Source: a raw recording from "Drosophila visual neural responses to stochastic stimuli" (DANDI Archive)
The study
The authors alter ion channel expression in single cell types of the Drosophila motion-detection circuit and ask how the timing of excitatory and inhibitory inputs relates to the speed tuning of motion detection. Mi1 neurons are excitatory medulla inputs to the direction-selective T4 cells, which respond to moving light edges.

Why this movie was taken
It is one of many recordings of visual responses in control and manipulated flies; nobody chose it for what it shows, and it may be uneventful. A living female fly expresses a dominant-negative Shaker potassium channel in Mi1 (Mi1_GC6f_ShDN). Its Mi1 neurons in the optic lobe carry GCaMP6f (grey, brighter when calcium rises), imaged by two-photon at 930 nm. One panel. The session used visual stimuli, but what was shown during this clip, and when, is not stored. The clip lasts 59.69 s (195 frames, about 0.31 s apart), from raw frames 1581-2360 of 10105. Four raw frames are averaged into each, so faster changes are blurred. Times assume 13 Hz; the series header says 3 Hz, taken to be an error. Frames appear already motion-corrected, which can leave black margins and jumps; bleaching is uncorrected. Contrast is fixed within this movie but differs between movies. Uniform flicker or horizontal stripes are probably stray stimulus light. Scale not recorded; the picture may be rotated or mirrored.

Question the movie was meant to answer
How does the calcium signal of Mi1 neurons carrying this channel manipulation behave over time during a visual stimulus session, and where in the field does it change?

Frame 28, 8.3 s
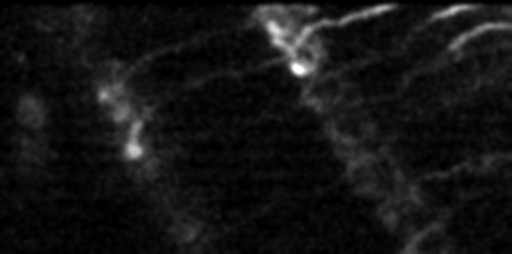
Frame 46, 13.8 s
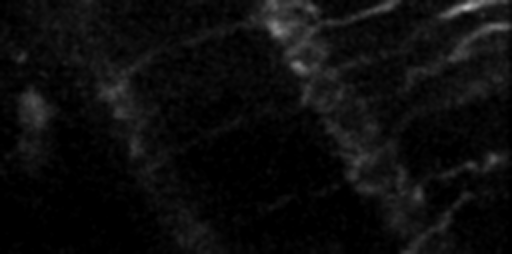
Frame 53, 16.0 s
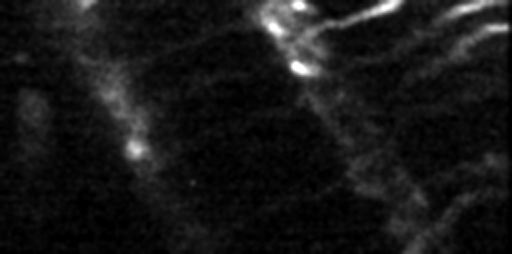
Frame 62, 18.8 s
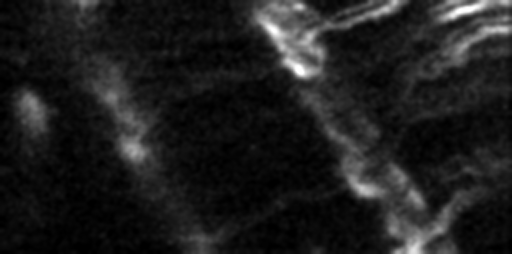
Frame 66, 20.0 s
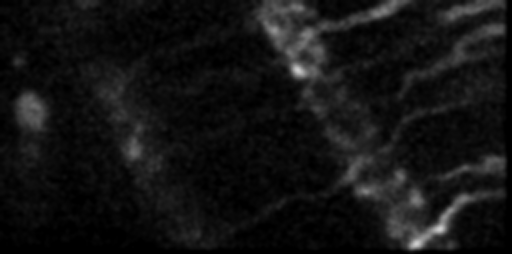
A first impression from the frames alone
The six light-linked responses seem to take two spatial forms, in the order A-B-B-A-A-B. Frames: in the first, fourth and fifth light periods (6.8-8.3, 35.4-35.7, 45.8-47.7 s) the dimmer band lights up as discrete outer spots, and in the fourth and fifth the second varicosity and a far-end dimmer-band spot are also strong. In the second, third and sixth (16.0-16.9, 25.8-28.0, 56.0-57.8 s) the outer spots merge into a haze, the partner spot dominates, and arbors at the field edge beside the group brighten in both bands. The notes treat the six rises as one repeated response. Inference: two stimulus types, directions or phases presented in mixed order could recruit different sets of columns. Caveats: the fourth period starts as A and looks more like B by 39.1 s. Beaded, A-like arbors also appear without stripes at 51.4 s, so alternating tissue depth could produce the same two forms.

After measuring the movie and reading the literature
Two response shapes probably reflect shifting focal plane
In one fly, five of six light responses of a group of visual neurons took either a beaded or a hazy form and one slid to the hazy form; both beaded ones came when different nerve fibres were in view, so tissue movement is the likelier cause, though two kinds of stimulus are not excluded.

The tests that would settle cause, a stimulus log and a measured depth, cannot be run, and one test of the favoured account came out mixed.

What is seen: in this one fly, five of six light responses fall into two spatial forms. Light periods, timed by stray-light stripes, last about 5 s and recur every 10 s. In periods 1 and 5 the dim band shows separate outer beads; in 2, 3 and 6 a haze replaces them, the partner spot dominates and arbors at the field edge brighten more. A combined score separates 33 beaded-period frames from 47 hazy-period frames completely. Period 4 was misassigned: it begins intermediate and becomes hazy within two seconds, awkward for one stimulus type per period.

What is inferred: a shift of focal plane is the likelier cause, about 65%. Normalised for brightness, the fibres visible around the group differ between forms: a held-out index is positive in both beaded periods and negative in the other four, and axons between the bands predict form in held-out periods, r = 0.90. In darkness the index turned positive in three multi-frame runs, all with above-median beaded scores; 10 of 15 such dark frames score above 2, against 17 of 83 in the other plane. Frames from all three show beads by eye. The fibre pattern jumps at the start of both beaded periods, not of period 6.

Against this: within periods, index and score track each other well only in period 3 and run opposite in period 4 (r = -0.63); an index from the inter-band axons alone puts hazy period 6 highest; beading alone barely differs by plane in the dark (0.36 against 0.34). Period 2 jumps at onset without turning beaded and stays hazy through strong defocus. The hazy form needs light as well as its plane. The fibres carry the calcium dye, so activity may leak into the index. Two stimulus types remain possible, about 15%.

The raw data's handling matters. A single plane projects moving tissue into one image, so depth change could produce the forms. Prior motion correction leaves a margin that hides the edge arbor in period 1. Four-frame averaging blurs fast onsets and could mix beads with haze, but not for whole 5-s periods; a single-frame index gave similar medians. The excerpt holds only six periods of a long session.

None of four other movies shows this group or pair. The source paper was unreadable. The nearest opened paper, PMC7318612, describes axial-motion artefacts in mouse synapse imaging; nothing beyond another probable instance is new here.

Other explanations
1. Two stimulus types, directions or phases recruiting different columns: about 15%. For: forms separate at onset from near-identical dark states (pre-onset form correlations 0.93-0.96); P6 turns B with no surround jump; B is almost confined to light (8% of dark frames); edge arbors and partner rise more in B. Against: P4 changes form within one period (1 of 6); fibres in view differ between A and B periods; no log.
2. Network state or adaptation under one stimulus: about 10%. For: outer/partner ratio falls during P1, P4 and P5 and P4's drift is not tracked by the index. Against: does not explain new fibres in view.
3. Mixture of depth and activity in the surround: about 8%; the surround index may partly report suppression of lower columns in P1 and P5 (difference maps).
4. In-plane correction, bleaching or display scaling: about 2%. The P1 margin removes the edge arbor, but residual shifts are 0.9 px s.d., the order is not monotonic, and ratios were used.

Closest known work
Nearest: PMC7318612 (passages opened). Same: axial shifts of several microns change the brightness of small structures such as synapses in single-plane two-photon recordings and can distort apparent activity. Differs: mouse cortex with a structural reference channel and measured displacement. Left as new: only that this fly clip probably shows the same kind of artefact.
PMC6823504 (passages opened): Mi1 at about 13 Hz under a full-field stochastic binary stimulus; voltage and glutamate, no two spatial forms in passages read.
PMC13211874 (passages opened): Mi1 GCaMP6f shows a transient then a plateau to full-field light; no two-form response in passages read.
PMC9518861 (abstract only): motion artefacts resemble neural signals in fluorescence traces.

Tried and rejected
- Soma brightness/shape as depth gauge: partial (held-out r 0.56, dark-to-light 0.73); soma calcium may change.
- Unnormalised surround pattern: held-out r 0.74 but not separable from surround activity; hence brightness-normalised fibre patterns.
- Nearest-neighbour matching within dark: weak (r 0.22 for full surround).
- All-geometry model trained in the dark: misplaced P2.
- Tile-displacement depth estimate failed on a library error, not repeated.
- Within-period tracking and single-frame index: run in a check, mixed result, reported as evidence against.
- Full-recording clustering, stimulus log and z-stack comparison: data not available.

